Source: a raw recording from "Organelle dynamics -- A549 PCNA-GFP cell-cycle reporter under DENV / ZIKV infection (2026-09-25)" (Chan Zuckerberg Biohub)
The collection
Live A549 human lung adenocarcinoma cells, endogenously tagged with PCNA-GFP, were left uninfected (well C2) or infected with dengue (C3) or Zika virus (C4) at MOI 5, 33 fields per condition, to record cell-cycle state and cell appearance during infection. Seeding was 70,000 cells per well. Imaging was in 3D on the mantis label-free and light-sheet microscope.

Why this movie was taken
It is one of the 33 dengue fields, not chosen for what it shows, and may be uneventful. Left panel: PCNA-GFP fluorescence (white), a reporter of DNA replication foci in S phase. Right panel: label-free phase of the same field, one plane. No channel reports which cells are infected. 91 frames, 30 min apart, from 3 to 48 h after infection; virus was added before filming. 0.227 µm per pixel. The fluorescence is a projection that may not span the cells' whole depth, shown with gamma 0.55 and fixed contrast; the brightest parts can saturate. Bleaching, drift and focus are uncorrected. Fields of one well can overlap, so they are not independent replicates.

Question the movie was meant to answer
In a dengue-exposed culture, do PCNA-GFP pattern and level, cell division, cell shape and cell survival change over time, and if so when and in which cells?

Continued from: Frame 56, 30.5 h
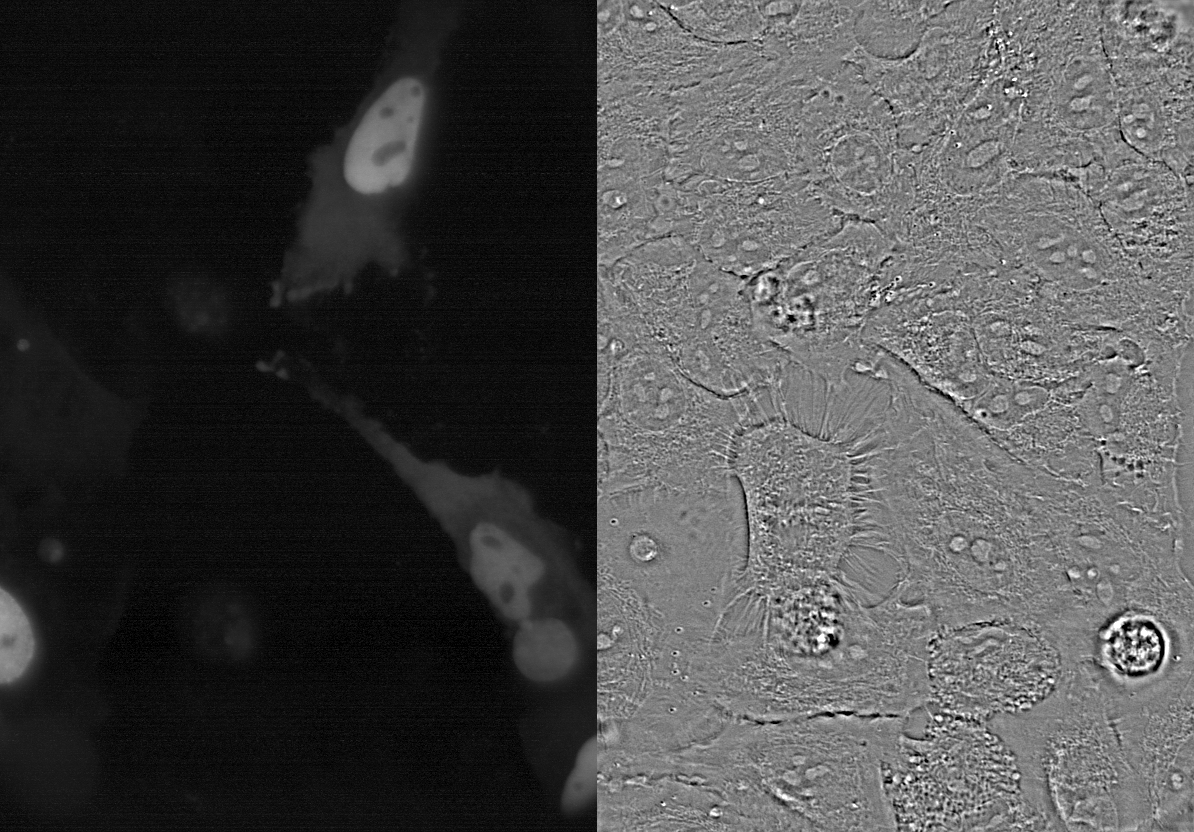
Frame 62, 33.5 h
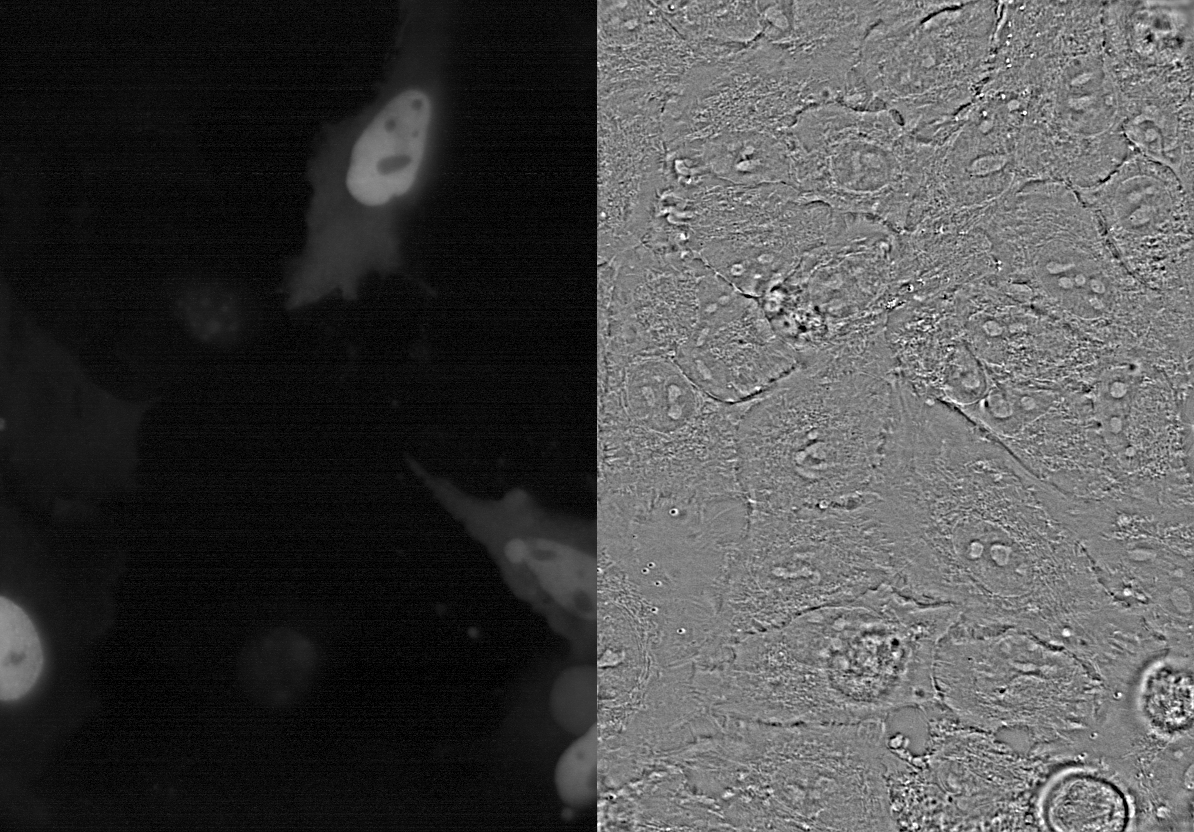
The central cell has divided, so mitosis still proceeds more than 30 h into virus exposure. Its retraction fibres are gone by 31 h as its margins respread, and two nuclei with readable nucleoli emerge in its former territory by 32 to 33.5 h. At the lower right, a cell without obvious PCNA-GFP rounds abruptly between 33 and 33.5 h, probably entering mitosis, since it has no blebs so far.

The surviving PCNA-positive daughter outlives her sister by about 6 h. After the second loss at 29.5 h her nuclear PCNA recovers poorly: its excess over the cytoplasm dips to about 2.4-fold at 31.5 h and is near 2.9-fold at 33.5 h, so repair is slower than after the first rupture or small breaks recur. Her nucleus keeps its nucleoli, and her tail tears near its tip by 32 h, leaving remnants on the substrate as her rear retracts. A small bulge beside her nucleus at 33.5 h may be a nuclear lobe.

The left nucleus remains smooth and undivided 9.5 h after its foci vanished, against the roughly 2 h G2 seen earlier. It may be delayed in G2 or arrested with replication unfinished; one cell cannot implicate dengue. The upper nucleus stays diffuse, and the corpses persist.

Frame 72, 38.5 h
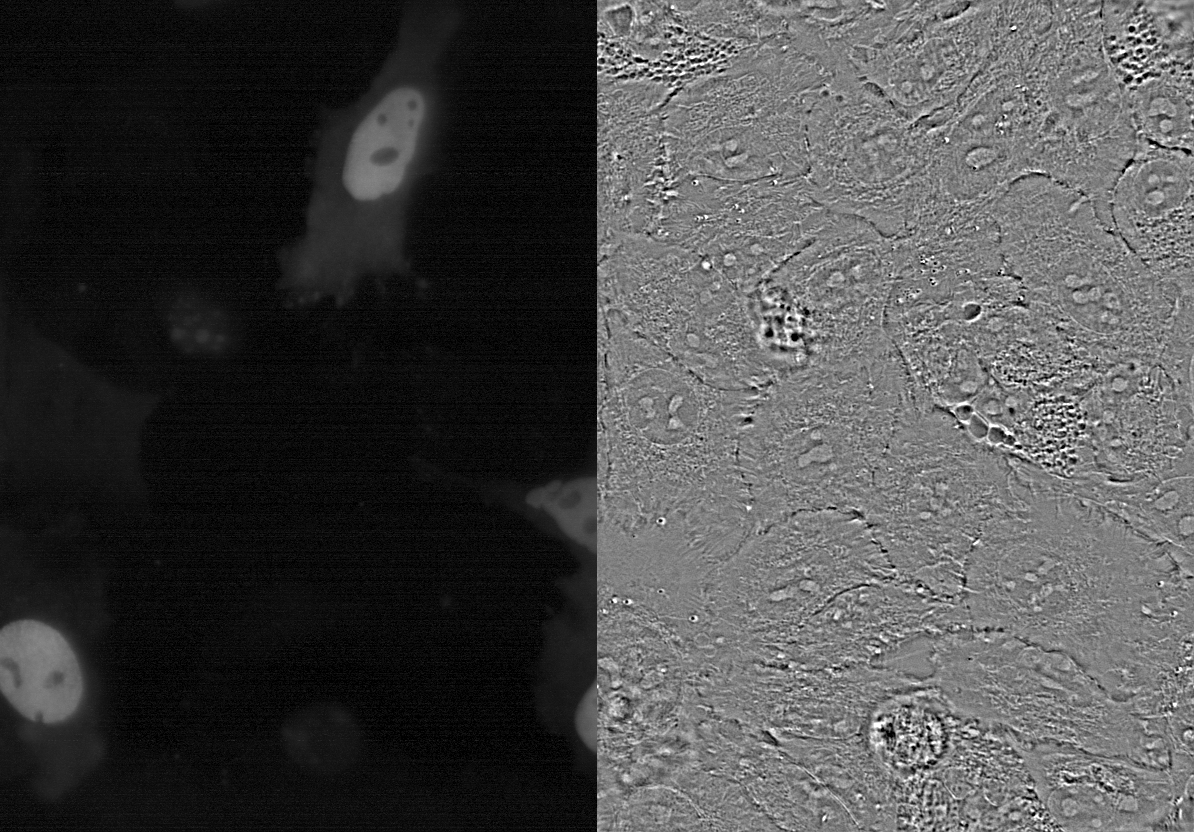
The culture keeps dividing late into virus exposure while a vacuolated state spreads to more cells. The lower-right cell did divide: granular daughters occupy its place by 34.5 h. Beside it, a second cell, rounded on radial fibres at 34.5 h, leaves blebbing material that flattens by 36 h, as after cytokinesis. A broad flat cell then retracts onto long fibres at 36.5 h and is two bodies by 37 h, with two readable nuclei by 38.5 h, while a cell beside the first corpse rounds at 37 h and cleaves by 37.5 h. The corpse shifts downward, probably carried by its moving neighbours.

From about 36 to 38.5 h, dense round vesicles fill cells at both upper corners and right of centre, with larger vacuoles along one border. Dengue-altered membranes or lipid storage are possible, but similar vesicles at 9 h show this need not be late infection damage.

The left nucleus stays smooth and undivided, so delay or arrest after S-phase foci were lost remains possible. A dim, lobed body with a brighter cap enters beneath it from 35 h and moves with it, probably an overlying dead cell. The surviving daughter's nuclear PCNA slowly rebuilds to about 3.6 times the cytoplasm by 36 h as she leaves view, her tail withdrawn to a faint remnant. The upper nucleus stays diffuse; no new death is clear.

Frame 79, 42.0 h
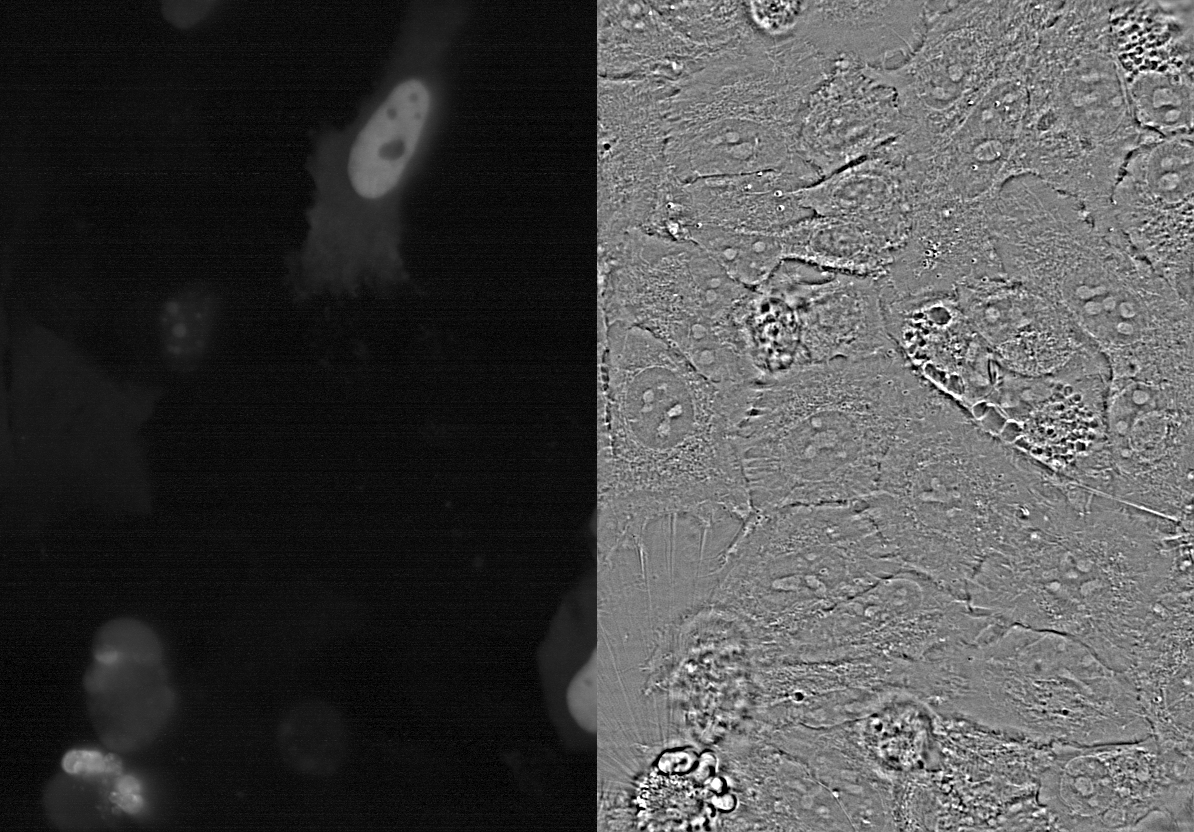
The left PCNA-positive cell, smooth and undivided for about 18 h since its foci vanished, dies instead of dividing. Its nucleus is intact, with nucleoli, through 41 h and narrows at 41.5 h. By 42 h it is broken into compact bright clumps inside a mass of large blebs, with straight retraction fibres where its lamella probably lay. This resembles apoptosis from interphase: mitosis would disperse PCNA evenly. A long G2, or arrest with unfinished replication, could reflect checkpoint stress or dengue, but neither is marked. The dim, lobed body beside it, present since 35 h, stays behind intact, so it is a separate object, probably an older dead cell.

Other cells still divide. Beside the second corpse, one becomes a smooth sphere by 40 h and is two cells by 40.5 h; a neighbour just above rounds then and cleaves by 41 h, and nuclei re-emerge around them by 42 h. A compact, weakly fluorescent body also drifts in at the top edge from 40.5 h, probably another corpse from outside the field.

Right of centre, vacuoles coarsen and line the sharpened border, whereas the upper-left cluster is no longer visible, so vacuolation is not uniformly progressive. The upper nucleus stays diffuse; the tailed daughter has left view.

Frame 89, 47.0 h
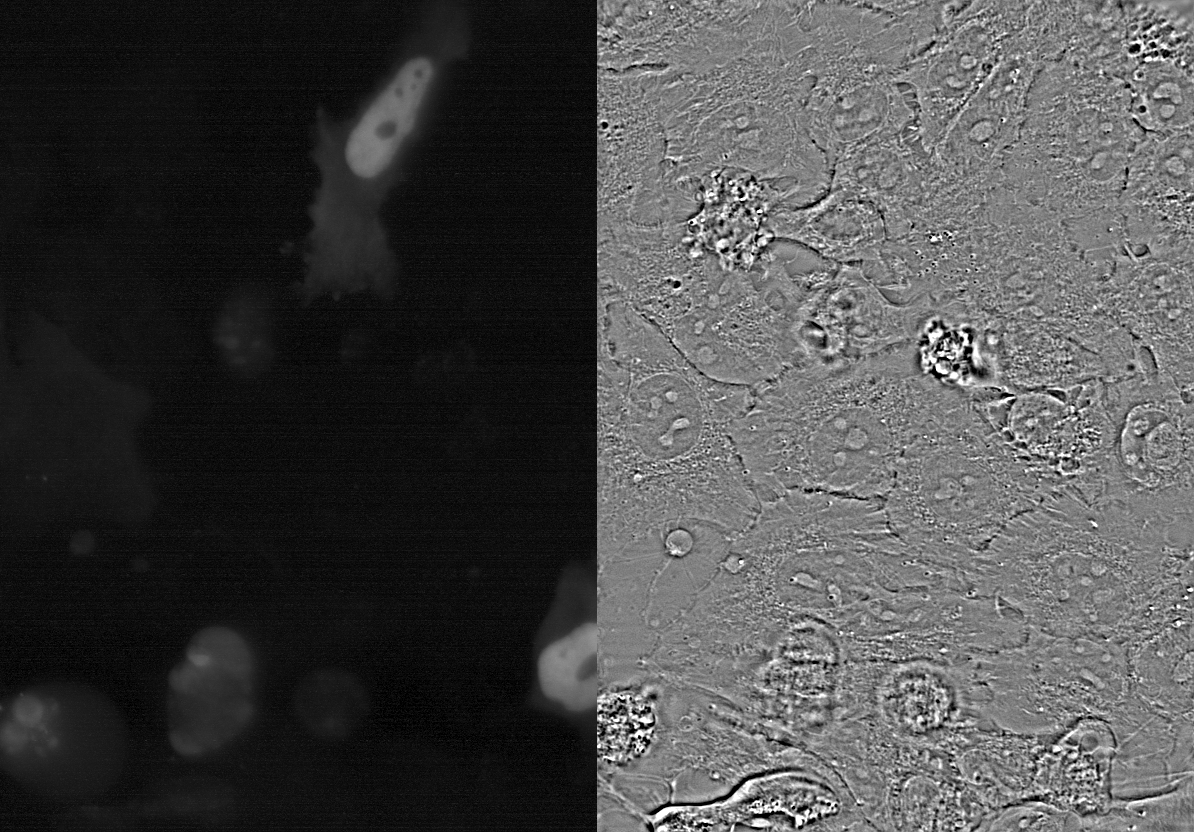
The left PCNA-positive cell passes from apoptotic fragmentation to probable secondary necrosis. Its fluorescent clumps consolidate into a rounded mass by 43.5 h, then dim sharply between 44.5 and 45.5 h as a faint balloon surrounds them. Soluble PCNA probably escapes through a failing membrane, leaving signal in a few small ring-shaped bodies; bleaching would not be so abrupt or confined to one cell. Its abandoned fibres break into beads and small vesicles.

Division continues: an upper-right cell is a smooth sphere at 44 h, two-lobed at 44.5 h and flat again by 45 h, and another, a sphere on radial fibres at 45.5 h, is spreading again by 46 h.

However, a cell at one end of the vacuolated patch, still flat with a readable nucleus at 45.5 h, roughens at 46 h, contracts into a dense granular body by 46.5 h and shrinks further by 47 h. A new blebbing mass also lies above the second corpse at 47 h, where the sheet was flat half an hour before. Both could be deaths, but post-mitotic blebbing remains possible, especially for the second. Vacuolation preceding collapse is suggestive, not proof of dengue damage, since its more vacuolated neighbours stay attached. The upper nucleus remains diffuse, even as neighbours die.

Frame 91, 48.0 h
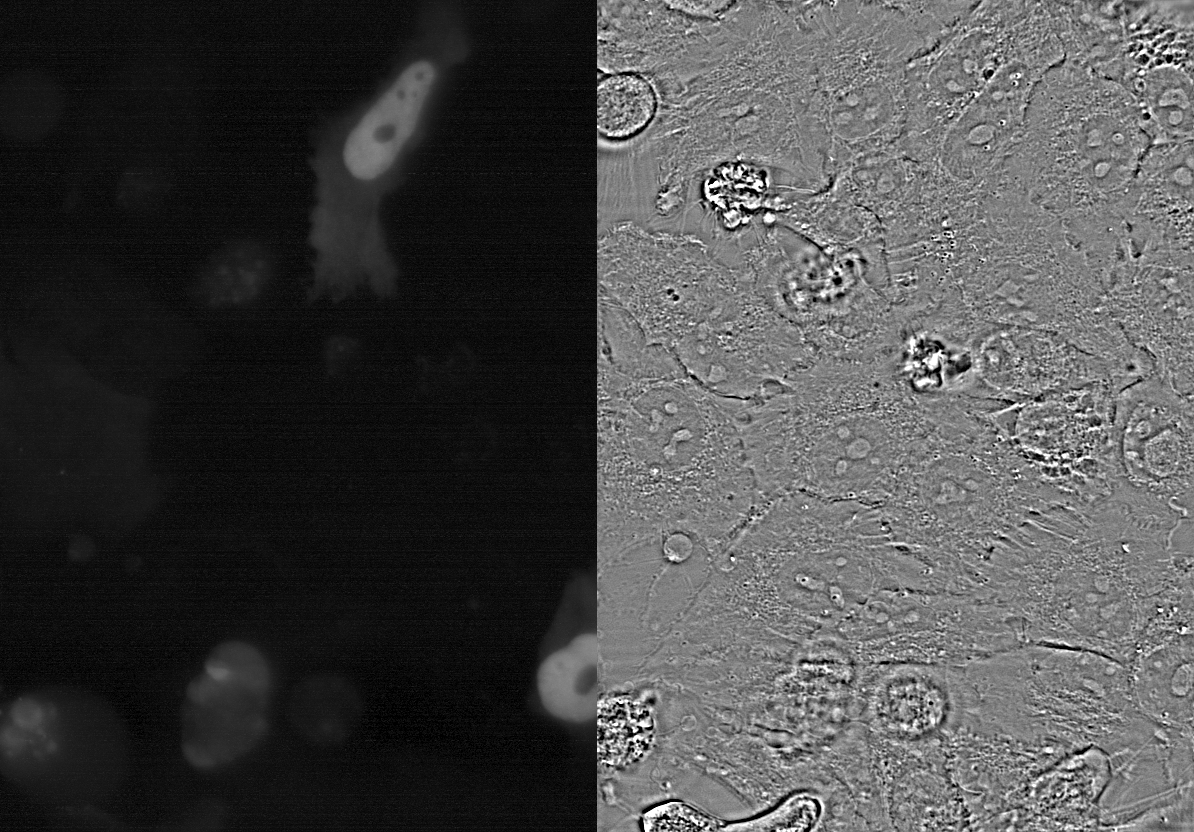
The two suspected deaths at 47 h now look real, because neither mass respreads. The blebbing cell above the second corpse draws its blebs into a compact, dense body on retraction fibres by 48 h, which fits apoptosis better than post-mitotic recovery. The granular body at the end of the vacuolated patch shrinks and becomes angular. Its vacuolated neighbour stays attached, though its nucleus is harder to read, so vacuolation does not lead promptly to collapse.

Mitotic entry probably continues to the end: a cell at the upper left edge rounds into a smooth sphere between 47.5 and 48 h, exposing retraction fibres. Along the bottom edge, another cell pulls its margins in to a narrow, two-lobed body, with its fate unresolved.

The upper PCNA-positive nucleus, like the lower-right one, remains diffuse with clear nucleoli; 45 h without foci suggests prolonged G1 or quiescence. No nucleus in view is replicating, although few carry detectable PCNA-GFP. Division and death thus coexist here, but without an infection marker this field alone cannot assign dengue as the cause.

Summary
These A549 cells form a migrating, proliferating sheet in which PCNA loads onto replicating DNA as foci and returns to a diffuse nuclear pool afterwards. One cell is already in S phase at 3 h. Its foci pass from fine speckle to rim foci (10.5 h) and large late foci (15 to 16 h), then vanish at 16.5 h. Its envelope has broken down by 18.5 h and it has two daughters by 19 h. A second cell enters S phase at 13 h and loses its foci within an hour, by 24 h, without a visible large-focus stage. It never divides, and it fragments at 42 h. An upper nucleus shows no foci for 45 h.

Mostly PCNA-GFP-undetectable neighbours divide repeatedly from about 5 h to 46 h, while migration and division largely fill the upper gap. Clear deaths begin at 19.5 to 20.5 h. Others follow at 21.5 to 22.5 h, 27 h (one daughter of the first S-phase cell) and 42 h, with probable deaths at 26.5 h, 46.5 h and 47 to 48 h.

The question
Partly answered. S-phase entry (13 h), S-phase completion (16.5 h) and mitosis (18.5 to 19 h) all occur after exposure, so none is blocked early. After 23.5 h no PCNA-positive nucleus in this field replicates. In a second dengue field about four nuclei also lose their foci between about 22.5 and 24 h, without coarse late foci, and are not seen to divide by 48 h; in three uninfected fields replicating nuclei are present long after 24 h. This suggests that DNA synthesis stops in exposed cells at about a day, but the fields come from one well per condition and few cells report PCNA. Cells without detectable PCNA-GFP still divide after 40 h here, so any block is not universal. PCNA level changes abruptly in a dying cell (44.5 to 45.5 h) and shifts from nucleus to cytoplasm in one daughter (27 and 29.5 h); slow changes cannot be separated from bleaching. Dividing cells round and respread, whereas dying cells bleb and condense without respreading. At 48 h several corpses lie in this field, against none or one in view in the uninfected frames sampled. Dengue remains a plausible but unproven cause, because infection is unmarked.

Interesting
1. The second S-phase cell stays smooth and undivided for about 18 h before dying. Six nuclei in two uninfected fields divided about 1.5 to 7 h after their foci vanished, and those followed closely showed coarse late foci first. It could be a long G2 or arrest with replication unfinished; moderate confidence, because part of the nucleus was out of view. Test: score foci loss and its timing blind in all wells, pulse with EdU, and stain for γH2AX, cyclin B1 and dengue antigen.

2. The first S-phase cell's daughters re-form deeply lobed nuclei. One blebs from 24 h and dies at 27 h. At that moment her sister's nucleus-to-cytoplasm PCNA ratio falls from about 9 to 2, recovers to 5 by 29 h, falls again at 29.5 h and partly recovers before she leaves view. This fits repeated envelope rupture and repair, known from other cells [PMC8657813]; the timing is clear, the cause a guess. Lobed nuclei also occur in an uninfected field. Test: track sister pairs in all wells with nuclear-import and BAF reporters, then stain for dengue antigen.

3. Dense vesicle clusters appear at 9 h, 28.5 h and from 36 h; some thin out, and the first vesicle-rich cell probably divides at 18 h. Similar clusters, and blebbing margins on cells that stay attached, occur in uninfected fields, so neither marks infection. Their identity is unknown. Test: stain for lipid, LAMP1 and dengue NS3 or dsRNA after live tracking.

